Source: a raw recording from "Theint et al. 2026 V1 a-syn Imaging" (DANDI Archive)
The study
Lewy body dementias involve alpha-synuclein aggregates in cortical neurons and impaired visual perception. The authors inject primary visual cortex (V1) of Thy1-jRGECO1a mice with alpha-synuclein pre-formed fibrils, which seed aggregates, or a control solution, and image the awake mice through a cranial window over the following months.

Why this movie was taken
It is one of many recordings collected to compare spontaneous and visually evoked activity. Here mouse 432, awake and head-fixed, faces a black screen 5 months after injection; the file does not say which injection it received. No stimulus is given. The plane is 73 µm deep in upper V1. jRGECO1a is a red calcium indicator that brightens in neurons and their processes when they fire; it does not report aggregates. Left: fluorescence, fixed contrast. Right: the same field as rise above each pixel's 30th percentile in this clip, black 0% to white +65%; faint flickering grain is photon noise. Pixels are 1.1 µm. The clip is a 59.6 s excerpt (600 of 3000 raw frames, at 10 Hz), four averaged per frame, so 0.4 s apart; brief events are blurred. Frames were rigidly aligned and smoothed; motion in depth and bleaching are uncorrected.

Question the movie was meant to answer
Which cells or processes, if any, change their calcium signal without visual stimulation, when, where and how often?

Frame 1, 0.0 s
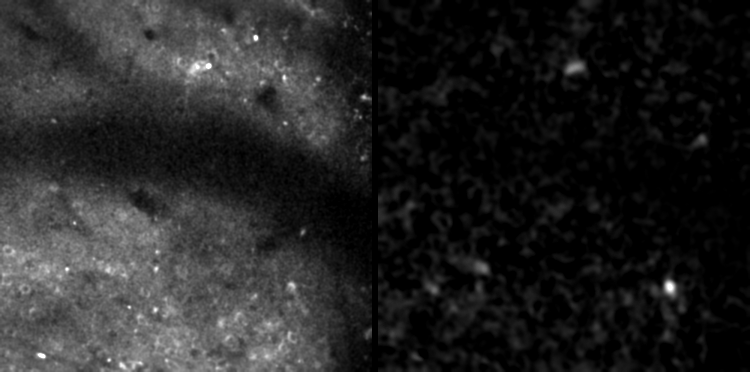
This is upper primary visual cortex in an awake mouse, where dendrites, axons and scattered cell bodies form a dense mesh. At 73 µm the plane probably lies near the layer 1/2 border. Thy1 drives jRGECO1a mainly in excitatory pyramidal neurons. When they spike, voltage-gated channels admit calcium, and the indicator brightens quickly and then dims over hundreds of milliseconds as calcium is cleared. Several somata appear as rings because the indicator is largely kept out of the nucleus. The wide dark band is probably the shadow of a surface vessel, and the small dark gaps are probably vessels crossing the plane. Steadily bright specks may be processes, indicator-filled cells or autofluorescent deposits, so brightness alone does not mean firing.

With only a black screen, any activity must come from ongoing cortical and arousal-related input. The test is whether seeded alpha-synuclein changes that activity, but this animal's injection is unknown and aggregates are not visible.

At the start, activity is sparse. One compact, roughly soma-sized source below the vessel is strongly elevated, so its neuron has probably just fired, perhaps before the clip began. Weaker rises appear in the bright cluster across the vessel, at the vessel's edge and in the lower neuropil. Most of the tissue is near baseline.

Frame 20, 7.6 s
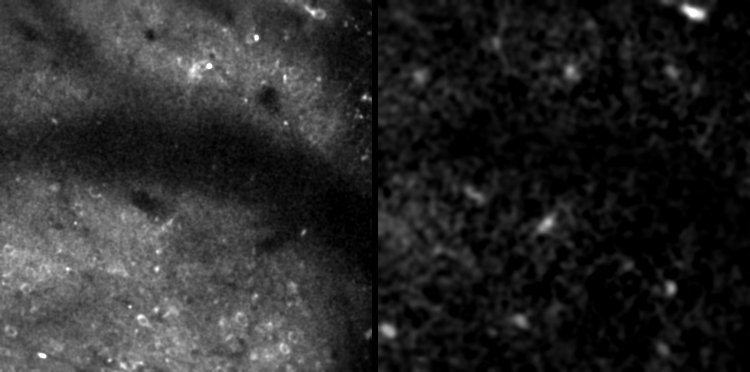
Individual V1 neurons are firing in brief, mostly separate episodes, and by 7.6 s several are active at once. The neuron that was bright at the start is back near baseline by 1.2 s, jumps again at 1.6 s, fades by 2.4 s and is modestly raised at 6.4-7.6 s, so it fires in repeated bouts. In other Thy1-jRGECO1a mice the signal halves in about 0.11-0.18 s after a response (PMC6181368), so a bout that ends can vanish within a frame or two here. At 2.4 s a ring-shaped soma near the vessel shadow lights up strongly, probably from a short burst of spikes, and has cleared by 3.6 s.

The bright cluster across the vessel rises repeatedly, with lulls at 1.2 and 4.0 s, so at least part of it is active tissue rather than an inert deposit. Two sources about 9 µm apart take turns in it: one, with thin processes, at 2.0-2.8 and 6.4-7.6 s, the other at 4.8-5.6 s. They could be two cells or two parts of one.

At 7.6 s a soma at the far upper edge and its adjoining process are strongest, while an elongated source below the vessel is probably a dendrite. Other somata join, and nearby neuropil brightens faintly. Shared input or arousal could explain this, but so could chance overlap.

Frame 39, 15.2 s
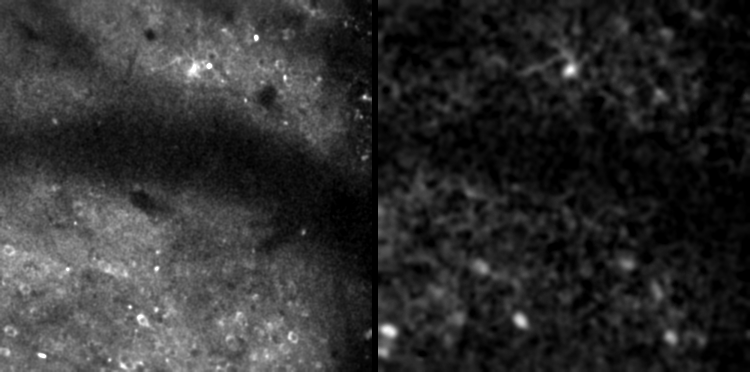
V1 neurons below the vessel fire strong, staggered bursts, then activity becomes widespread twice, near 13.2 and 15.2 s. A low soma is the brightest in the field at 8.0-8.4 s, while the far-upper soma and the presumed dendrite dim by 8.8 s. A ring-shaped soma farther down bursts at 9.6 s, falls to about half at 10.0 s, bursts again at 10.8 s and climbs once more to 12.4-13.2 s. A soma nearer the vessel shadow peaks at 11.2 s and decays over about a second. The neuron at the lower edge rises at 11.2, 12.0, 14.0 and 14.4 s and stays raised to 15.2 s, so several cells fire repeatedly.

At 13.2 s neuropil fluorescence rises by about 7%, just as the cluster across the vessel, the far-upper soma and the ring-shaped soma are all active. The low soma then fires again at 14.8-15.2 s.

At 15.2 s the cluster shows its structure: a bright core with thin processes that brighten with it. This is probably one neuron's soma or apical branch point with its dendrites, filled by backpropagating spikes or a dendritic calcium spike; the 0.4 s averaging hides which came first.

Neuropil haze peaks at 13.2 and 15.2 s, when several cells are active, while fixed specks and rings stay in place. That pairing favours shared input, perhaps linked to arousal, over motion in depth.

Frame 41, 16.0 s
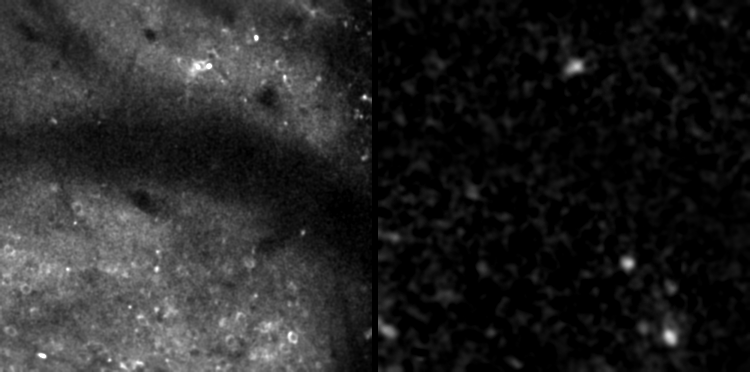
The shared rise breaks up within 0.8 s, and neurons peak and decline at different times. The low soma that was strong at 15.2 s falls to about a third by 15.6 s, as expected if its burst has ended, while a soma nearer the vessel shadow goes from weak to the brightest in the field, probably from a brief burst of spikes, and is already declining at 16.0 s. The neuron at the lower edge stays high through 15.6 s, then falls. The ring-shaped soma farther down dips at 15.6 s and rebounds at 16.0 s, perhaps by firing again.

Across the vessel, the processes lose their signal by 15.6 s while the core stays raised. Thin dendrites usually clear calcium faster than somata, which would explain this. At 16.0 s the core fades and a source about 9 µm away in the same cluster takes over. Fixed specks and rings keep their places, so this looks more like a second cell, or another part of the same one, becoming active than a shift in depth.

The neuropil haze collapses while these cells remain active, so its link to somatic firing is loose.

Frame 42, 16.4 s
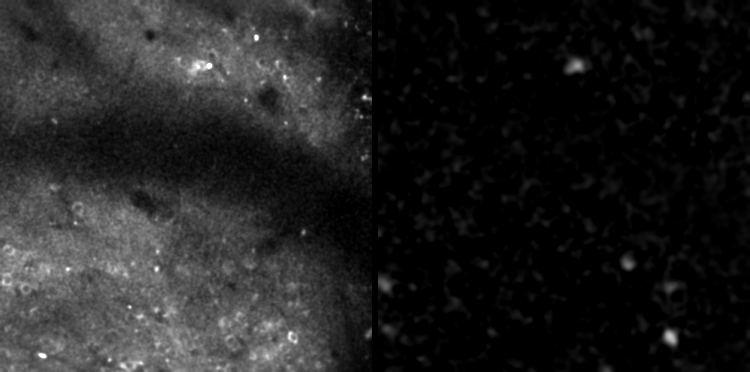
The shared episode keeps winding down, leaving a few V1 neurons with raised calcium against neuropil that is now quieter still. The soma nearer the vessel shadow falls to roughly 60% of its 16.0 s signal, as expected if its burst is ending and pumps and buffers are clearing calcium. The ring-shaped soma farther down stays as bright as before. The indicator would have dimmed noticeably in 0.4 s without new spikes, so this cell has probably kept firing. The active source across the vessel also stays raised, slightly weaker.

At the edge of the field below the vessel, the recurrently active neuron fades while a ring-shaped soma above it rises modestly, perhaps from a few spikes. This turnover suggests that neurons are not simply following one common signal. A faint outline above the persistent lower soma is too weak to call firing.

The small dark gap and the fixed specks look as they did at 16.0 s, so these changes are better read as calcium than as a shift in depth.

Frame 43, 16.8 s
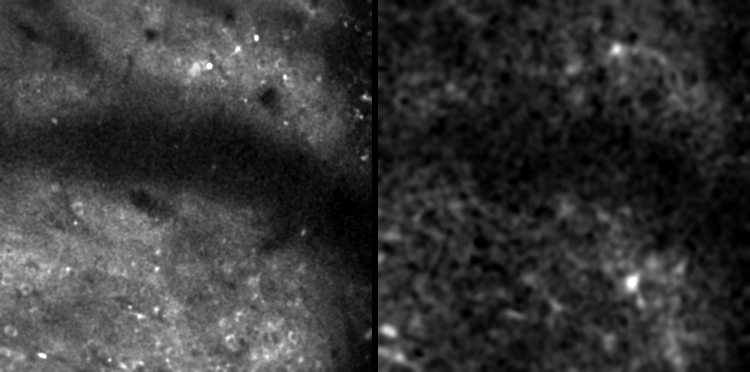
A wave of neuropil activity sweeps the whole field within 0.4 s, and the set of active sources changes with it. Fluorescence rises by about 11% on both sides of the vessel, while the small dark gap, the fixed specks and most ring-shaped outlines stay where they were. A shift in depth large enough to do this should have changed them, so many dendrites and axons have probably taken up calcium together, as expected of brief shared input. In other V1 recordings neuropil fluctuations are likewise coherent over at least 200 µm (PMC5519560).

Against this, the ring-shaped soma farther down, the soma nearer the vessel shadow and the active source across the vessel all fall steeply. One frame spans two or more half-decay times of the indicator in this mouse line (PMC6181368), so these cells may simply have stopped firing.

A different source, about 20 µm below the soma nearer the vessel, becomes the strongest, with a short extension that suggests a soma or dendrite filled by spikes. Across the vessel, a bright spot appears with a faint curved process, probably a dendrite or axon. Short processes also brighten in the lower tissue. A small depth change is not excluded, but it is no longer needed.

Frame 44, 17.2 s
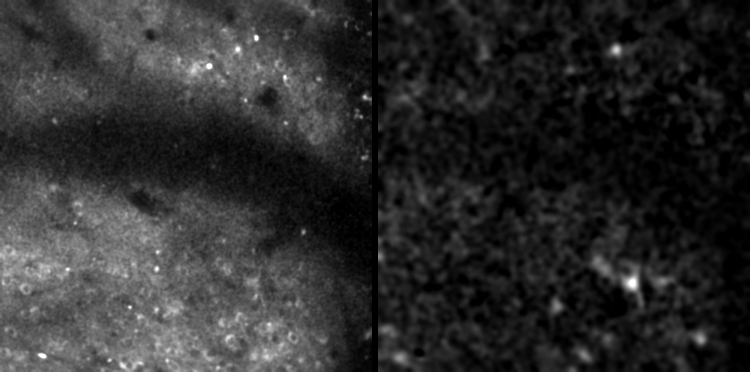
The neuropil wave subsides to about half its height, while the neuron that lit up below the vessel keeps firing. Its signal is as strong as at 16.8 s and its thin extension is now clearer, so a spike-driven calcium rise in a soma or dendritic branch point is likely; without new spikes the indicator should have dimmed by now. A weaker neighbour toward the vessel and a few small sources lower down also rise, perhaps recruited by the same input.

The neuropil falls fastest across the vessel. The fixed specks and rings barely change, so this is better explained by shared input ending and calcium clearing from thin dendrites and axons than by tissue moving in depth, although a slight shift is not excluded.

Across the vessel, the compact spot keeps its signal while its curved process nearly vanishes. Faster calcium clearance in a thin process would do this, but so would the process slipping out of focus, and one frame cannot separate them.

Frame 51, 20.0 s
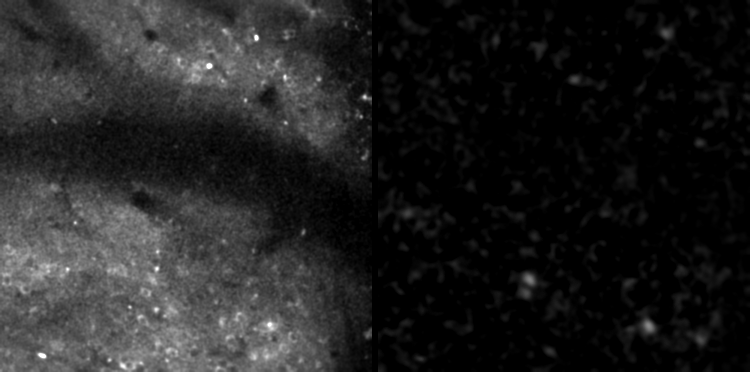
Firing across V1 dwindles to short, separate transients in single neurons, nearly all below the vessel. The strong source there dims to roughly two thirds by 17.6 s, is weak at 18.0 s and gone by 18.4 s. That is slower than the indicator alone decays, so its firing probably tapered off rather than stopped at once. The spot across the vessel is already gone by 17.6 s, which fits a neuron or process that simply stopped.

Other cells then take turns. The low ring-shaped soma brightens at 17.6 s, subsides, and brightens again at 19.2 s, probably two brief bursts. The one beside the small dark gap below the vessel peaks at 18.0 s and fades by 18.4 s, and a compact source toward the tissue edge peaks at 18.4 s. A source in the far corner is raised at 17.2-18.0 s. A bright lower soma stays raised from 18.8 to 20.0 s, when a two-lobed source newly appears.

Neuropil signal rises modestly at 18.8-19.2 s, then almost vanishes by 20.0 s. The fixed structure is steady across this fall, so it probably marks a drop in neuropil calcium and not a change of plane.

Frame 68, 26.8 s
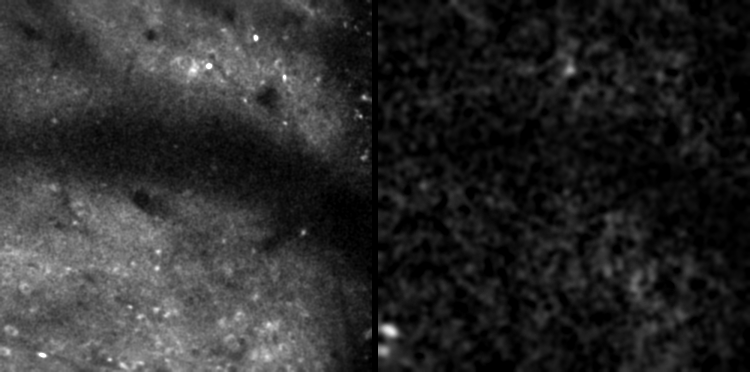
V1 goes through its quietest stretch so far, broken by isolated single-cell events. The two-lobed source and the bright lower soma have both faded by 21.2 s, and by 21.6 s almost nothing is raised. At 22.4 s two compact sources below the vessel are weakly raised amid neuropil haze. One weak source at the vessel's far edge is raised at 21.2, 22.4 and 23.2 s, so it probably fires repeatedly or holds its calcium up.

At 24.0 s a neuron below the vessel, silent in the frames before, becomes by far the strongest source, with a faint chain of signal running from it toward the lower edge. It is back at baseline 0.4 s later, probably a single brief burst. The ring-shaped soma near the vessel shadow follows more weakly at 24.8 s.

At 26.8 s the lower-edge neuron that fired repeatedly around 11-16 s fires again, with a close neighbour, and their rings show in the fluorescence. The branching source across the vessel rises again, more modestly. Neuropil signal rises by about 6% at the same time, and many small structures in the lower tissue lose sharpness, so a depth shift probably contributes here and shared input remains unproven.

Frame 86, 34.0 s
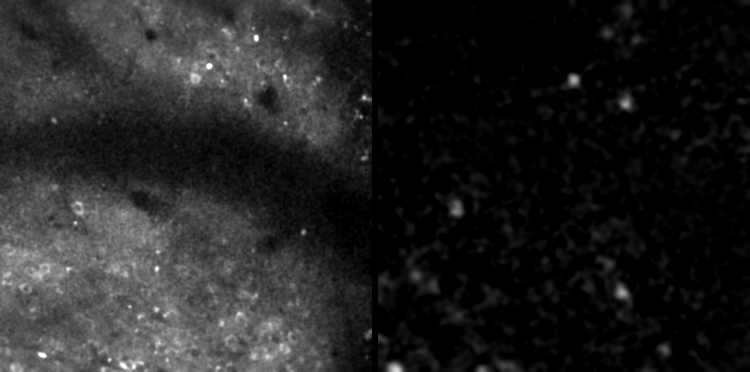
The tissue moves between 27.2 and 29.6 s, most clearly at 28.0-28.4 s, when paired bright and dark edges flank the fixed specks and the cell outlines match neighbouring frames least well. Rises in that stretch, including a haze of about 7% at 27.2 s and a lower-edge source at 29.2 s, are therefore uncertain. V1 is almost silent by 30.4 s.

In the steadier plane that follows, neurons on both sides of the vessel become active at different times. A source beside the dark gap rises at 31.2 s, holds through 32.4 s and falls to about half by 32.8 s, as expected of a bout of firing. A ring-shaped soma about 11 µm below the branching core across the vessel, first raised at 29.6-30.0 s, builds to a peak at 33.2-33.6 s, suggesting sustained firing in a separate cell.

Below the vessel, one soma jumps at 32.8 s, stays strong to 33.6 s and is weak by 34.0 s. Of two neighbours about 35 µm apart, the stronger fades as the weaker brightens, so they probably fire independently. The ring-shaped soma near the vessel shadow peaks at 33.6 s and is already down by more than half at 34.0 s. Neuropil haze accompanies the 32.4-33.6 s activity but then vanishes while several somata stay raised, again a loose link.

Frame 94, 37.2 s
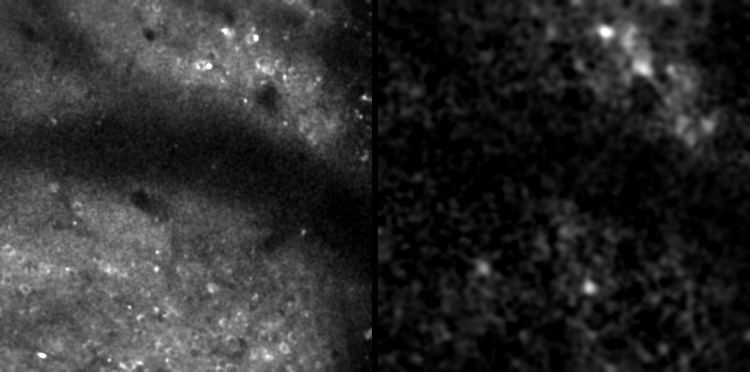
Activity in V1 dies away by 35.2 s, then returns mainly across the vessel. The source beside the dark gap peaks again at 34.4 s and is weak 0.8 s later, consistent with calcium clearing after another bout. A neuropil patch beyond the gap rises at 35.6-36.0 s, drops by 36.8 s, and returns more widely at 37.2 s as a band with several bright spots and a thin process. The band rises about three times as much as the neuropil below the vessel, so dendrites and axons there probably receive or carry shared local input. The plane settles slightly differently at 35.6 s, which could add to the first rise but hardly to its return.

In the far-upper group, one soma is raised at 36.0-36.4 s and its neighbour is strongest at 36.8-37.2 s. One soma below the vessel brightens by 36.0 s, peaks at 36.4 s and stays raised while the haze comes and goes, so it probably fires repeatedly.

The ring-shaped soma near the vessel shadow, well below its 33.6 s peak by 34.4 s, is modestly raised again at 36.8 s and lost by 37.2 s. A few spikes would explain this, since the indicator dims that quickly.

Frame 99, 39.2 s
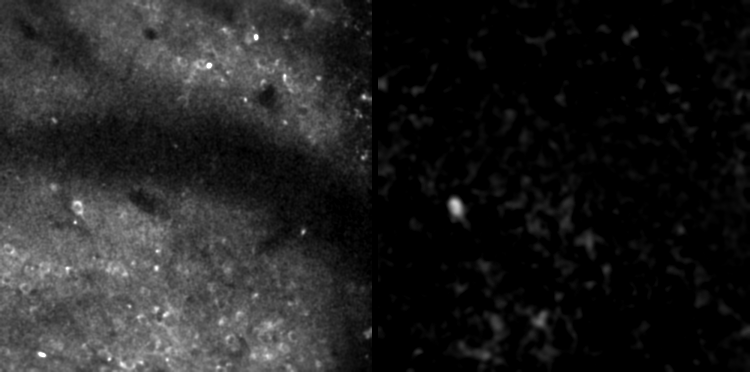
Several neighbouring V1 neurons across the vessel reach a joint peak at 37.6 s, probably driven by shared local input. The neuropil band present at 37.2 s strengthens, and about six compact sources light up within it, several of them clear ring-shaped somata. The strongest, about 30 µm from the dark gap toward the far-upper group, tapers into a process, as expected of a soma and its dendrite; it is not the source at the gap's border that fired at 31-34 s, which stays quiet now. By 38.0 s the band has faded to under half while the far-upper soma and the tapered source stay raised. By 38.4 s these are weak too. Either calcium clears more slowly from cell bodies than from fine processes, or the somata spike for slightly longer. Below the vessel, one source strengthens as another fades, so the episode is mostly local.

After a near-silent 38.4-38.8 s, the ring-shaped soma near the vessel shadow suddenly brightens at 39.2 s while its surroundings stay quiet. Its outline was faintly visible beforehand, and the dark gap and fixed specks beside it do not change, so a burst of spikes is the best explanation.

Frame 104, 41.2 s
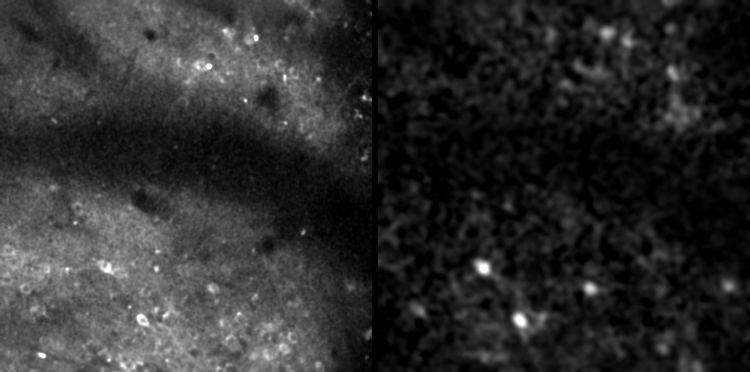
Below the vessel, V1 neurons fire in an overlapping succession, each with its own time course. The ring-shaped soma near the vessel shadow holds its signal to 39.6 s, falls to about 60% at 40.0 s and is nearly gone by 40.8 s. Its outline stays visible during this graded decay, which is slower than the indicator alone, so a burst that tapers off, followed by calcium clearance, fits well.

A soma farther down rises at 40.0 s, dips, then climbs more strongly to 41.2 s, probably two bouts of spiking. Another, about 120 µm away toward the tissue edge, appears at 40.0 s, holds its peak through 40.8 s and is falling by 41.2 s. A source near the lower corner is strong at 40.0 s and fades over the next second. The low ring-shaped soma, barely raised at 40.8 s, jumps at 41.2 s, probably with a fresh burst.

Across the vessel, the core flashes at 40.0 s, with patchy neuropil beyond the dark gap that persists to 41.2 s, when far-upper somata rise modestly. Several neurons are active on both sides at 40.0 s, so brief shared input is possible, but their different decays argue against a single common drive. The fixed structure is steady throughout.

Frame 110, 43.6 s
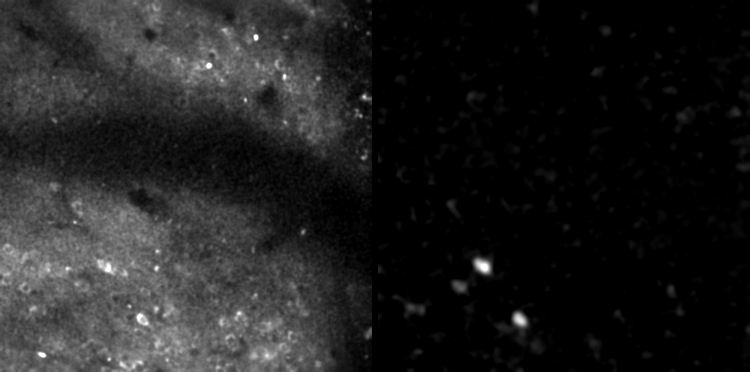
Two neurons below the vessel, about 70 µm apart, dominate V1 activity and keep firing on and off while the other cells and the neuropil fall quiet. The low ring-shaped soma strengthens to 42.0 s, when a short, probably dendritic, process beside it is also raised. It loses about a quarter of its signal at 42.4 s, rebounds to its highest at 43.2 s and is slightly lower at 43.6 s. The other, nearer the vessel, fades gradually to 42.4 s, then climbs to 43.6 s. Repeated bursts with calcium clearance between them fit best. Both dip at 42.4 s, so a shared pause in input is possible, but their courses before it differ, which argues against purely common drive.

Other sources are fleeting. The soma toward the tissue edge is gone by 41.6 s, when the ring-shaped soma in the far corner and a pair beside it flash, fading by 42.0 s. A soma at the far upper edge flashes at 42.8 s and is weak by 43.2 s. Such losses are no faster than the indicator allows after a brief burst.

At 42.8 s neuropil fluorescence peaks about 6% above its usual level; by 43.6 s it is about 5% below while the fixed structure stays put, so this quiet is probably a real lull in dendritic and axonal activity.

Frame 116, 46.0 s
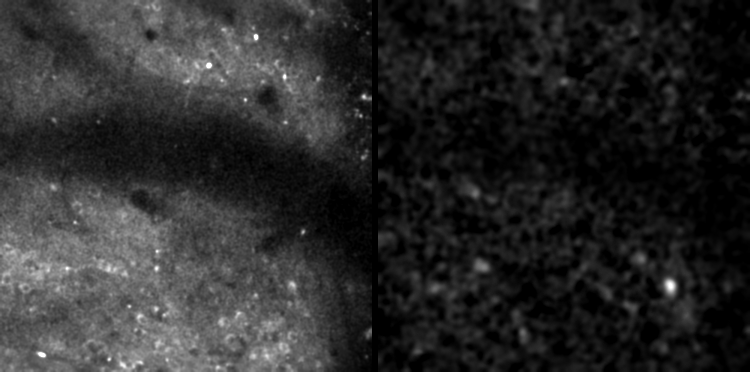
The two neurons below the vessel now part company. The one nearer the vessel holds its signal through 45.2 s, then falls in steps to less than half at 46.0 s, probably because sustained spiking tapers off and calcium is cleared. The low ring-shaped soma drops by half at 44.0 s, partly rebounds at 44.4 s and is weak by 44.8 s, probably one last short bout. A small neighbouring source vanishes and returns with it, perhaps a dendrite of the same cell or a partner sharing its input; the tissue shows no change of plane.

A soma toward the tissue edge, the one that was bright at the start, is weakly raised at 44.4 s and jumps to become the strongest at 46.0 s, probably through a burst. At 45.6 s a faint strand ends near it, perhaps its dendrite, but it barely exceeds the grain.

Across the vessel, patchy neuropil signal rises at 44.4-44.8 s, suggesting local input. One source there is raised from 44.8 s and strongest at 45.2 s, and another at the far upper edge flashes at 45.6 s. The diffuse haze at 46.0 s comes with no loss of fixed structure, so it is probably weak neuropil activity.

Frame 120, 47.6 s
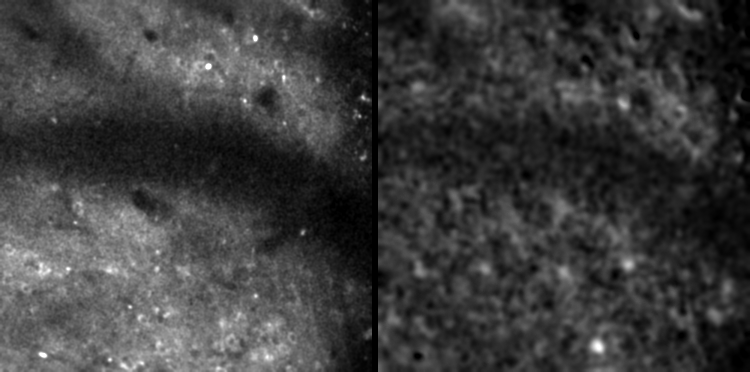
Single V1 neurons take turns firing until 47.2 s. At 47.6 s neuropil signal then surges across the whole plane, and the tissue moves slightly as well. The neuron nearer the vessel that dominated at 41-45 s strengthens again at 46.4 s and holds through 47.2 s, suggesting another bout of sustained spiking. Across the vessel, a compact source near the shadow and a patch beyond the dark gap build over 46.4-47.2 s, which fits local activity, while a far-upper soma flashes at 46.8 s.

The soma toward the tissue edge loses half its signal by 46.4 s and holds there at 46.8 s. That is no faster than jRGECO1a decays in this mouse line (PMC6181368), so it fits the burst at 46.0 s ending, with some firing afterwards.

At 47.6 s fluorescence rises by about 10% on both banks. Paired bright and dark edges appear beside fixed specks, and several outlines change, so a displaced plane contributes. A comparable neuropil wave at 16.8 s came without such displacement, so shared input probably contributes too. A body movement could cause both, but in other work running in darkness has little overall effect on V1 pyramidal cells (PMC5946730). A strong new source low in the tissue is probably a soma firing, or one entering focus.

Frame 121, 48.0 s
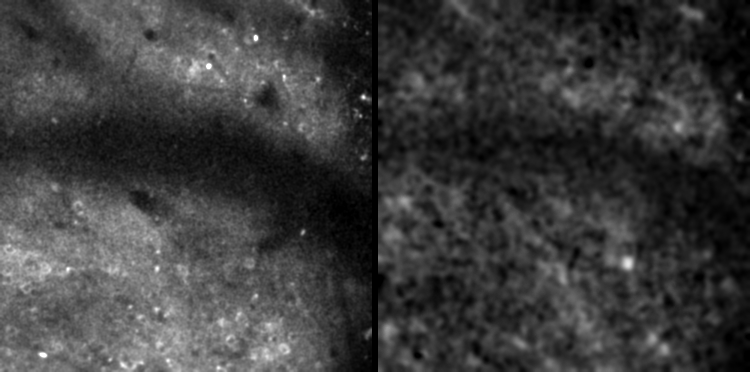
The neuropil surge persists for a second frame while the individual active sources turn over. The strong source low in the tissue falls to a small fraction of its signal, and three compact sources below the vessel are lost. The indicator can dim that far in 0.4 s in this mouse line (PMC6181368), so brief bursts that ended are as good an explanation as structures passing through focus, although the fixed outlines have changed a little and the plane has probably shifted.

The soma nearer the vessel shadow that fired at 11.2 and 15.6 s was already raised and is now the strongest. It lies at the same place in both earlier bouts and persists through the shift, which favours spiking, although its ring also becomes clearer, so focus may add to the rise. A ring-shaped soma in the lower corner rises more weakly, with the same ambiguity.

Neuropil signal stays high on both banks, in patches across the vessel, notably beyond the dark gap, where it also rose at 35.6-38.0 and 46.4-47.2 s. Recurrence at one place suggests local input there, with some contribution from motion still possible.

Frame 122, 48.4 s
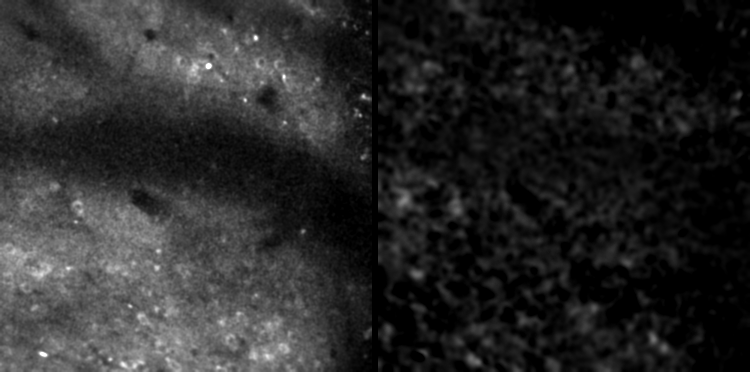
The neuropil surge ends. Signal falls across almost all of this V1 plane within 0.4 s, returning to about its level before 47.6 s on both sides of the vessel, including the patches beyond the dark gap. The dark gap keeps its size and the fixed structure changes only slightly from 48.0 s, so a shared input ending, with calcium clearing quickly from thin dendrites and axons, probably explains most of the fall. Some outlines look clearer, as they would when the haze around them lifts, though slight motion may add to this.

The soma nearer the vessel shadow drops from strongest in the field to weak, and its ring fades in the fluorescence too. This mouse line's indicator can lose most of its signal in 0.4 s, so the fall fits firing that has stopped; it does not by itself count against the 48.0 s burst.

A few weak sources survive, notably near the vessel shadow and in the lower corner, perhaps from continued low-rate firing.

